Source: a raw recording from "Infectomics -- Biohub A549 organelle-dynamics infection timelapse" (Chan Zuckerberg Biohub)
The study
Live A549 human lung adenocarcinoma cells carrying a fluorescent organelle reporter and a viral-infection sensor are imaged over time on Mantis, a combined label-free and light-sheet microscope. The collection compares organelles in uninfected and virus-infected cells; with this marker it lists uninfected controls (wells B1, B4) and dengue virus at MOI 5 (wells B2, C4).

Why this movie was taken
It is one uninfected control field, well B4, with no virus or vehicle added; it was not selected for any event. Top: fluorescence, green = SEC61B (endoplasmic reticulum), magenta = mCherry infection sensor. From general knowledge, not the record, such sensors are anchored in the ER and move into the nucleus when cut by the viral protease. Bottom: label-free phase of the same field, one plane. 0.182 µm per pixel; 50 frames, 26.6 min apart, from 3.5 to 25.24 h after the other wells were infected. Fluorescence is a projection that may not span the whole cell depth, shown at gamma 0.7 with fixed contrast; the brightest parts can saturate. Bleaching, drift and focus are uncorrected. Fields of one well may overlap.

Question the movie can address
Without virus, how do the cells, the ER marker and the sensor's level and location behave over about 22 h, and does anything change?

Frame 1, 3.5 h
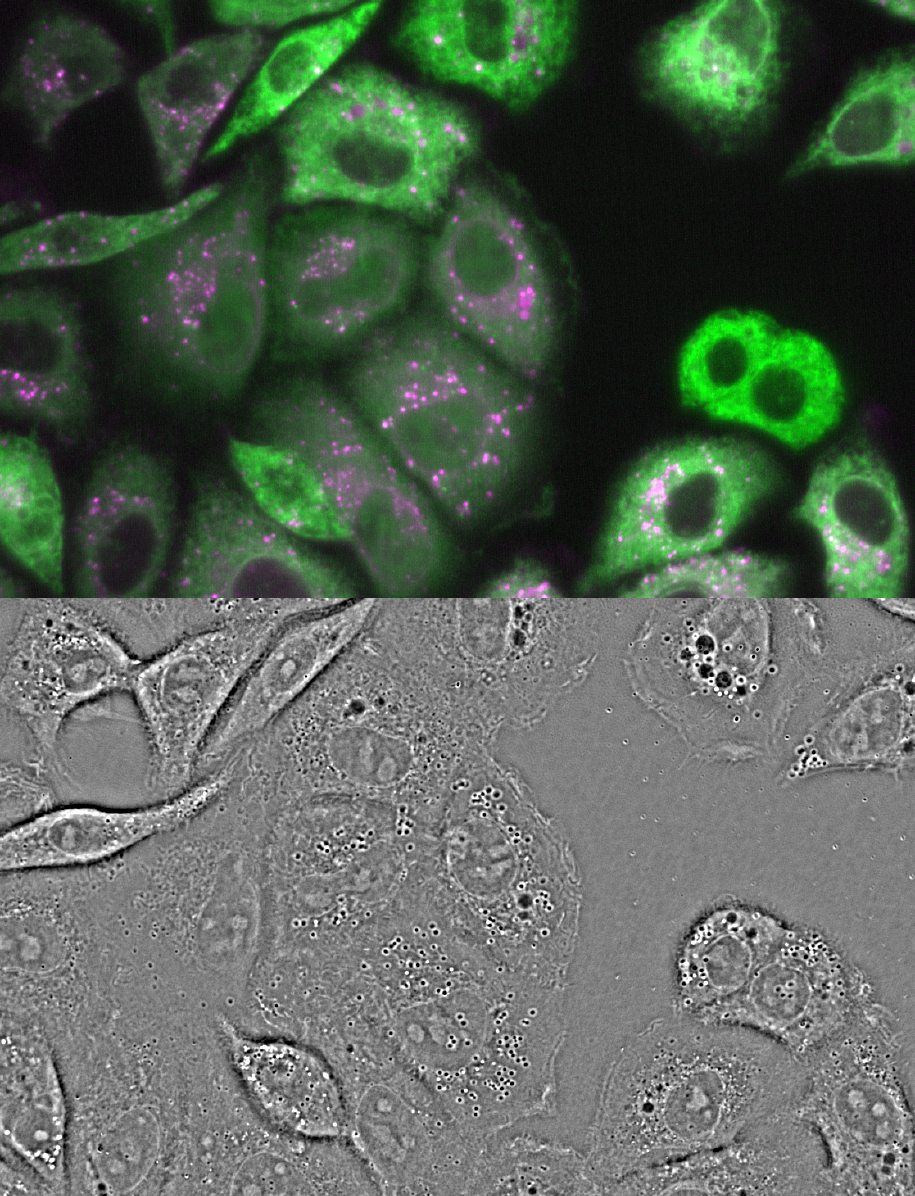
These A549 cells, a lung adenocarcinoma line, carry a tag on SEC61B, a small subunit of the ER channel through which new secretory and membrane proteins pass. The tag therefore marks the nuclear envelope and the ER continuous with it. Flaviviruses such as dengue build their replication sites from ER membrane, and ER-anchored sensors of this kind release mCherry into the nucleus when the viral protease cuts them [PMC9640912]. With no virus here, the film tests how much the ER and the sensor vary on their own.

The culture is healthy and subconfluent: the cells are attached, their nuclei are intact with clear nucleoli, and none is evidently in mitosis. SEC61B level differs greatly between neighbours, probably through unequal reporter expression and because thin, spread cells hold less ER per area than compact ones. It is strongest in a compact pair of nuclei, either recent sisters or one binucleate cell, where no sensor is detectable.

In most other cells the sensor sits in perinuclear puncta, with a weak diffuse pool and, in several, a faint rim along the nuclear envelope, as expected of intact ER-anchored sensor. No nucleus is filled with it. The puncta are probably lysosomes, where mCherry keeps its fluorescence [PMC3931630], though aggregates are possible. Refractile granules, probably lipid droplets or lamellar bodies, crowd the same region in several spread cells but do not coincide with the puncta, so they are separate organelles.

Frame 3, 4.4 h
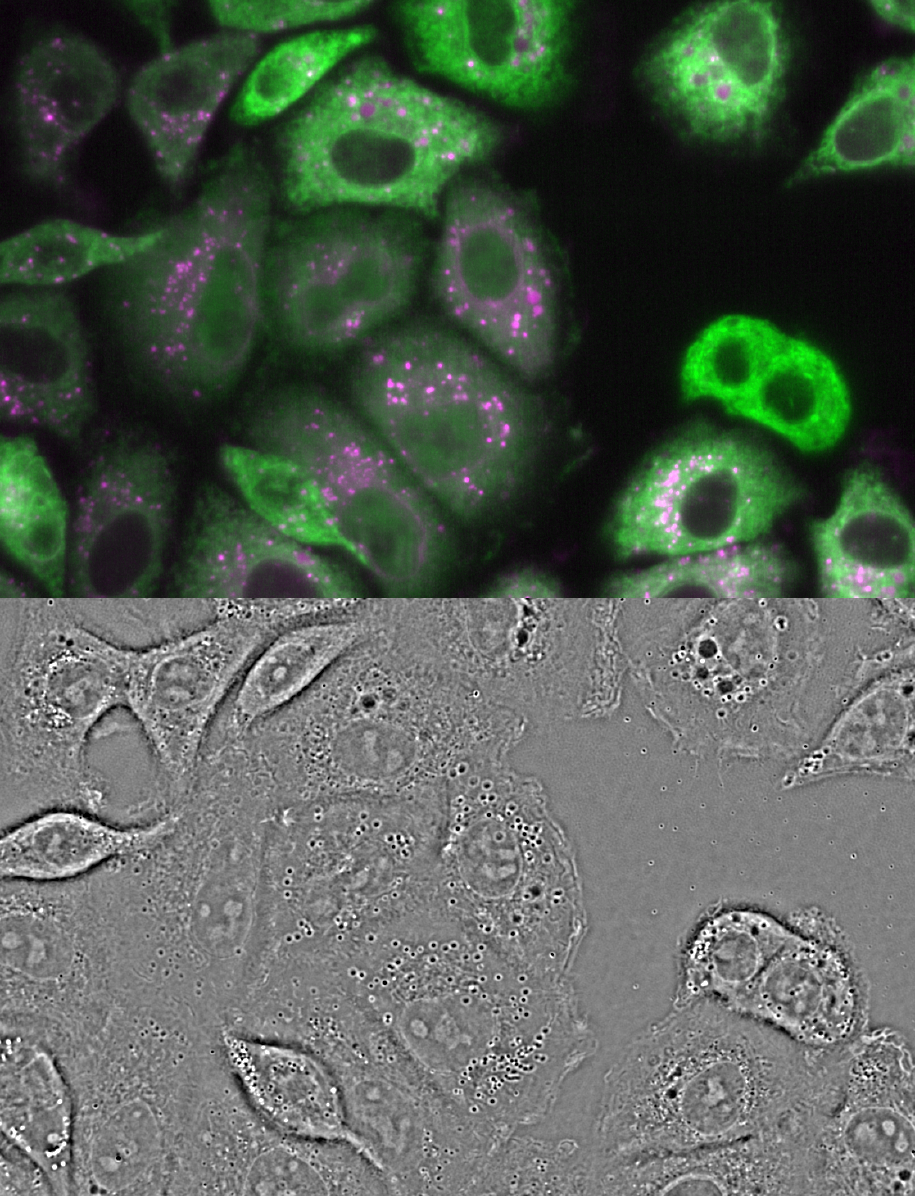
The cells are remodelling their shape and adhesions while the sensor stays uncut and the ER keeps its layout, although SEC61B is already slightly dimmer across the field. Two spindle cells pull in their tapered ends. The SEC61B-bright one beside the spread sheet stays long until 3.9 h, then shortens and thickens by 4.4 h, and the one at the sheet's left flank withdraws its tip more steadily. A third spindle cell, lying over the sheet, extends a thin tail instead. This is probably actomyosin contraction and adhesion turnover in migrating cells. Rounding for mitosis is unlikely so far, because both shortened cells keep an intact nucleus.

The sensor puncta redistribute within the perinuclear cytoplasm, gathering into clusters beside the nucleus in one large sheet cell. This fits vesicles carried along microtubules better than fixed aggregates, though it does not prove they are lysosomes. No nucleus gains clear mCherry, so there is no cleavage-like signal.

In the compact pair, phase now shows a line between the nuclei, favouring two closely apposed cells over one binucleate cell.

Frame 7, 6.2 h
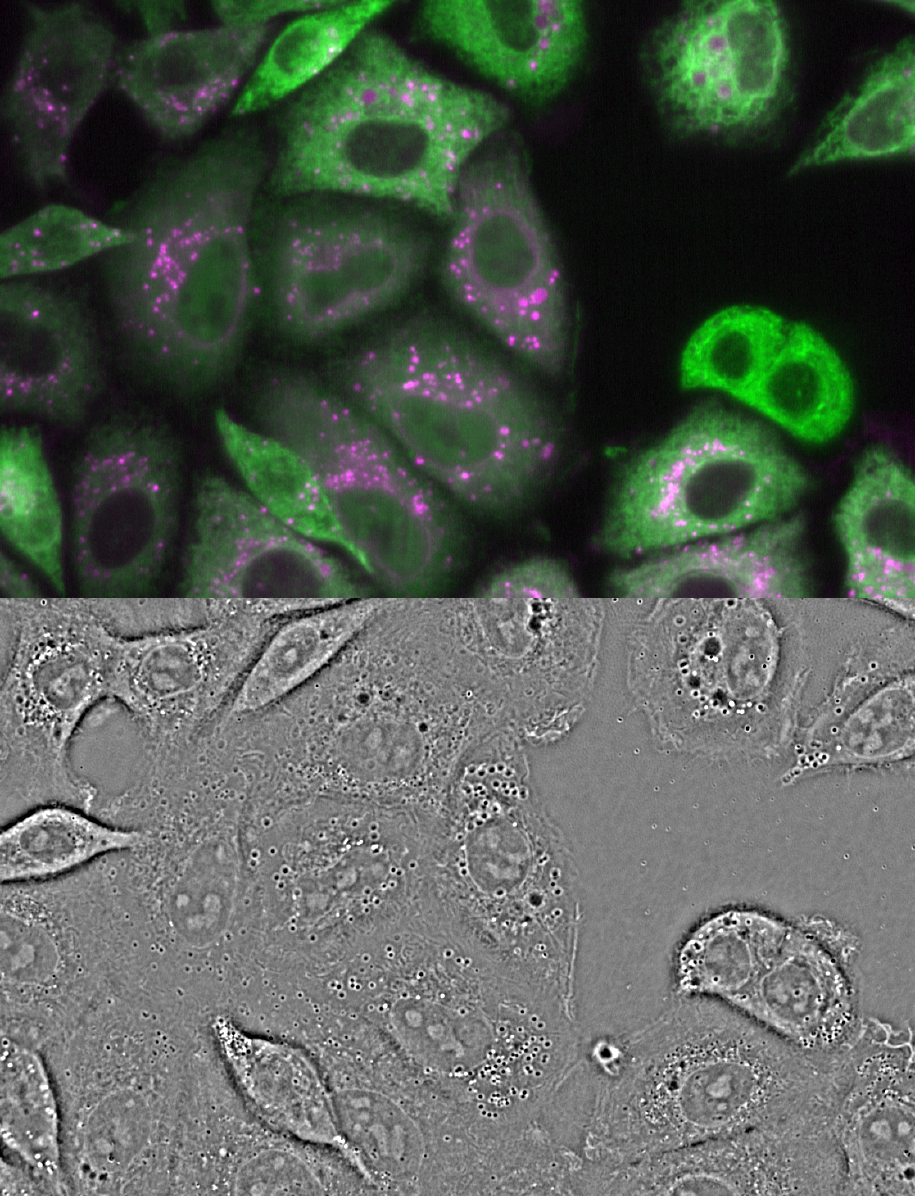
The cells keep changing shape while their sensor stays uncut. Only the ER's layout is constant: SEC61B has dimmed by about a fifth across the field since 3.5 h, in still and moving cells alike, so the loss is not tied to migration and could be bleaching or lower expression. The SEC61B-bright spindle cell reverses its earlier shortening: it is drawn out again by 4.8 h and still slender at 6.2 h, with an intact nucleus. That argues for a contraction and extension cycle of migration rather than preparation for mitosis. The spindle cell at the left flank slowly withdraws its tip further.

The compact pair stays together. A notch at its free side is deepest at 4.8 h and then partly closes, and by 6.2 h a darker seam separates the SEC61B signal of the two halves, strengthening the case for two apposed cells. Ruffles along their outer margin show active membrane.

In the large sheet cell, sensor puncta disperse by 4.8 h and partly regroup by 6.2 h, so their clustering is reversible. In the isolated cell with large vacuole-like bodies, sensor-rich spots appear to coincide with those bodies, supporting, without proving, endolysosomal storage. No nucleus fills with mCherry.

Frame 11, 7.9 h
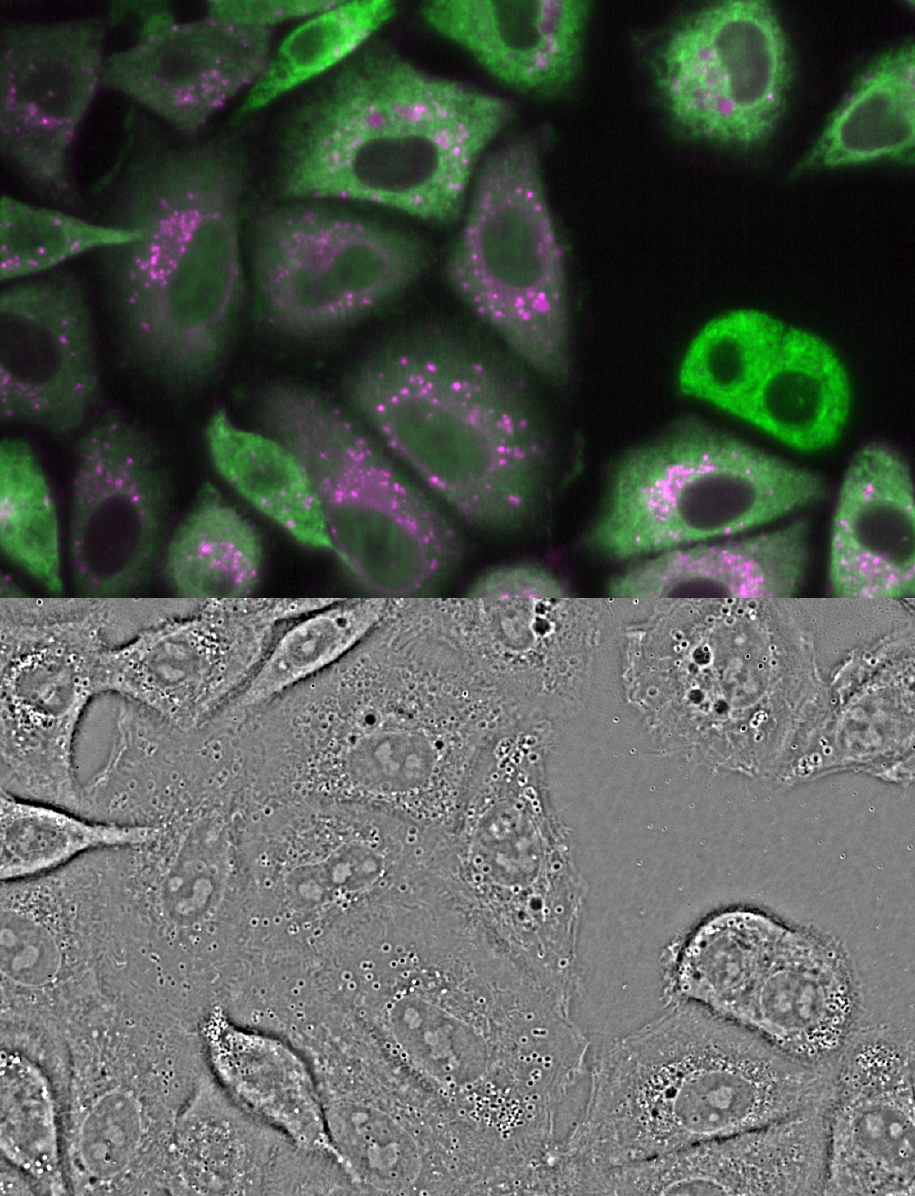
One cell at the lower edge of the sheet passes through what is almost certainly mitosis. At 6.2 h it is spread, with a distinct oval nucleus. By 6.6 h it has pulled in and rounded, leaving thin retraction fibres on the substrate. At 7.0 h it is a compact sphere whose centre holds a dark band free of both SEC61B and sensor, probably the chromosomes and spindle, from which ER is normally excluded [PMC9066052]. By 7.5 to 7.9 h a smaller cell is flattening again, with sensor puncta gathered centrally. It would be one daughter, with its sister outside the field; cleavage itself is not seen. Its mCherry stays in puncta, so even this disruption produces no cleavage-like nuclear filling.

The left-flank spindle cell stops withdrawing its tip and draws out a long thin process while its body moves away, probably a stretched, still-adherent tail. In the compact pair, the seam is sharp at 7.0 h but indistinct by 7.9 h as the notch fills; overlap between two cells could explain this, but a binucleate cell is not excluded.

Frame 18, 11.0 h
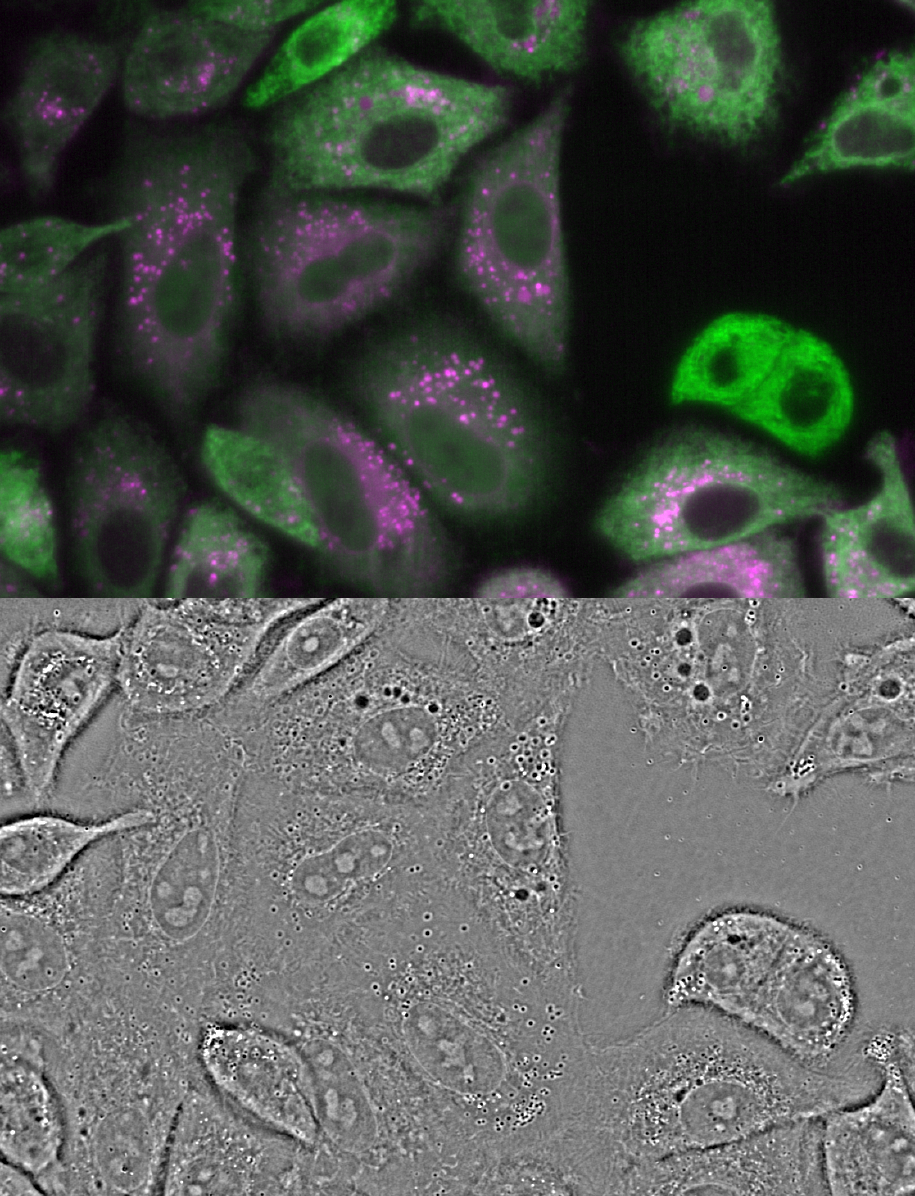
The cells keep migrating and trafficking membrane, and their sensor remains uncut, while SEC61B is now about a third dimmer across the field than at 3.5 h. In the SEC61B-bright cell at the sheet-free right edge, a large round body appears beside the nucleus at 10.2 h, when the margin next to it is ruffling, and is much smaller by 11.0 h. It excludes SEC61B, so the ER is displaced around it. A fluid-filled vacuole that then shrinks, perhaps a macropinosome, fits better than ER swelling, though neither its origin nor fluid loss is directly shown.

The lower right cell pulls its broad margin back by 9.3 h, leaving a narrow, knob-tipped process. The granule-filled tip stays almost where the old margin was while the rest of the edge recedes, so this is a still-adherent remnant of retraction rather than new outgrowth. The spindle cell over the sheet shortens and broadens again with its nucleus intact, continuing its contraction and extension cycle. In the sheet cell beneath it, sensor puncta shift to the far side of the nucleus, suggesting the whole perinuclear region has been repositioned.

The compact pair's seam returns and is continuous by 11.0 h, so its earlier blurring was probably overlap between two cells. No nucleus gains mCherry.

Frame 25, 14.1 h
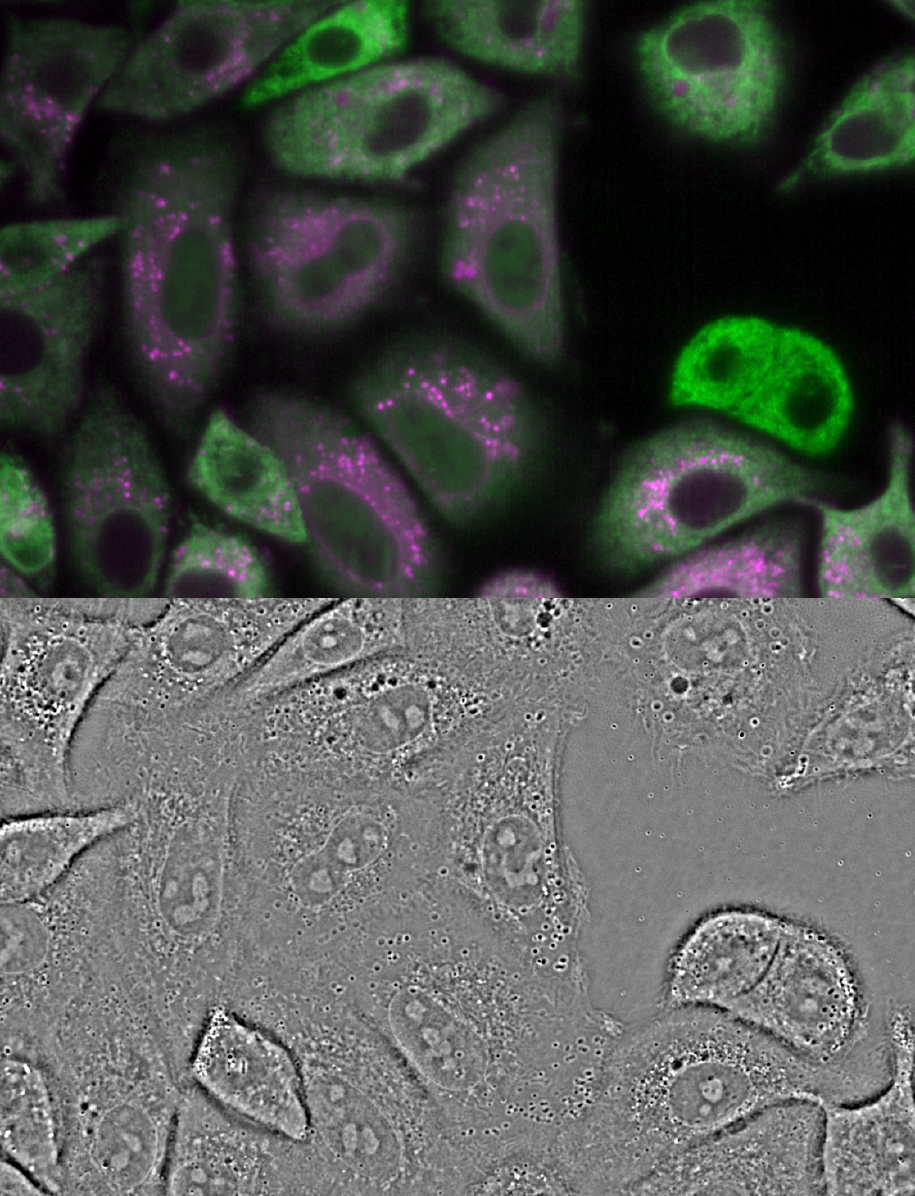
The cells keep migrating without virus, and their sensor still looks uncut. In several sheet cells the faint mCherry rim along the nuclear envelope persists, as expected for intact, ER-anchored sensor, while the nuclear interior gains no mCherry. In the cell with the two-lobed nucleus, a diffuse mCherry patch strengthens in the nuclear indentation, probably the Golgi-centrosome region, with distinct puncta still embedded in it at 13.7 h. The smoother look at 14.1 h is a softer focus, so it is not evidence that puncta dissolved.

The lower right cell spreads its margin out around the knob-tipped process into a blunt protrusion by 12.4 h, then withdraws it again to leave a slender one by 14.1 h, so the edge cycles around a roughly anchored tip. The spindle cell over the sheet shortens into an angular shape with its nucleus intact, again not mitotic rounding. The right-edge cell's vacuole is gone, supporting a transient compartment. The compact pair remains joined with a sharp phase seam, strengthening the two-cell reading, though cleavage was never seen. It covers the same area as at 3.5 h, about 430 square micrometres, yet its SEC61B is about 30% dimmer, so ER dilution by spreading cannot explain the loss there.

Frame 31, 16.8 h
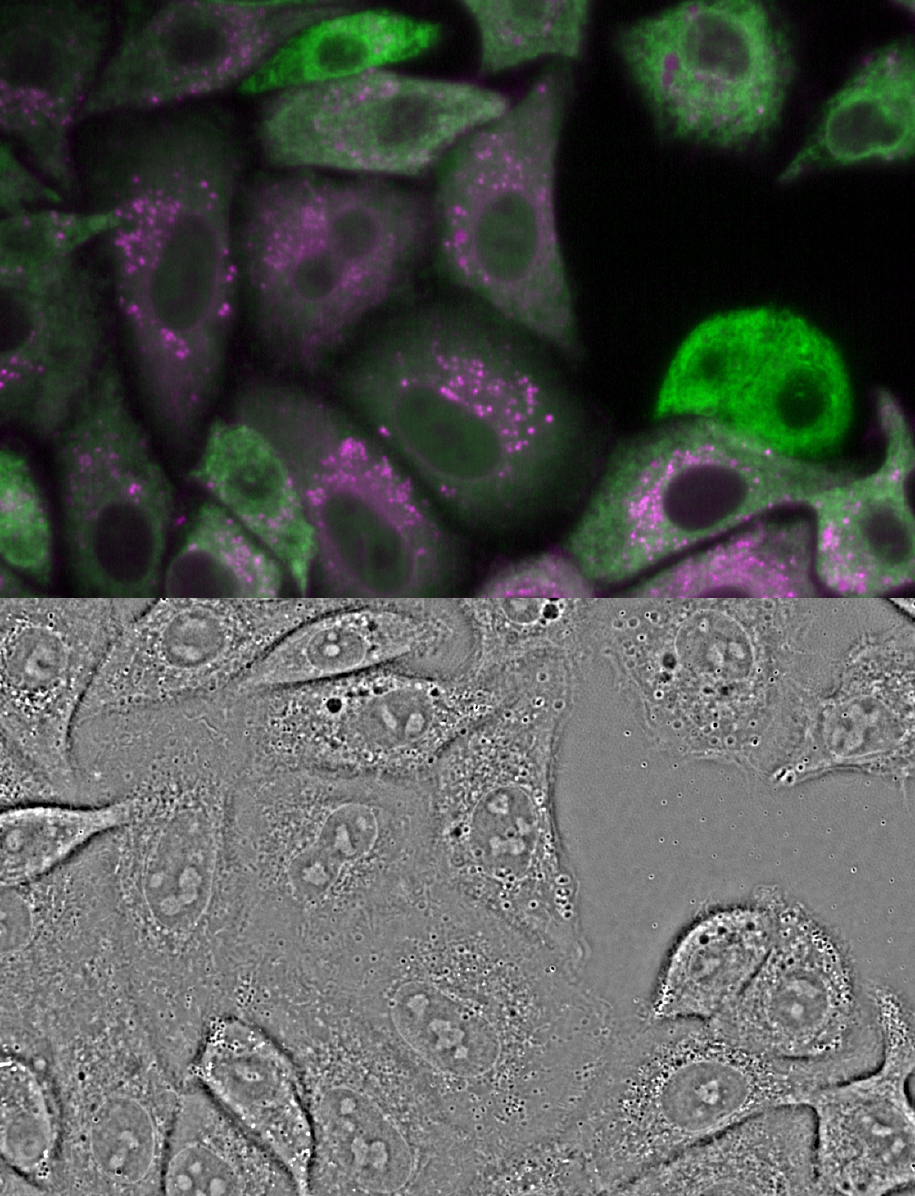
The two halves of the compact pair now behave independently. From about 15.5 h the right half loosens its rounded outline, and by 16.8 h it lies flatter behind a ruffled margin, while the left half stays thick and sharp-edged. Separate control of adhesion and actin protrusion in two neighbouring cells explains this best, and the phase seam persists. The seam in SEC61B is faint by 16.8 h, probably because the spreading cell overlaps its partner.

Migration continues elsewhere. The SEC61B-bright spindle cell beside the sheet extends a thin lamella at its free end, and the spindle cell over the sheet lengthens again, its nucleus intact.

In the isolated upper right cell, two dark phase bodies, one beside the nucleus and one below it, each carry a sensor spot and a gap in SEC61B. The lower spot is the brighter at 15.0 h and fades by 16.8 h as its body becomes indistinct in phase, while the one beside the nucleus keeps its spot. mCherry inside compartments that ER does not enter strengthens the case for endolysosomal storage, though lysosomal identity is untested and focus may contribute to the fading. Puncta in the left sheet cell regroup beside its nucleus. No nucleus fills with mCherry, so the sensor remains at baseline.

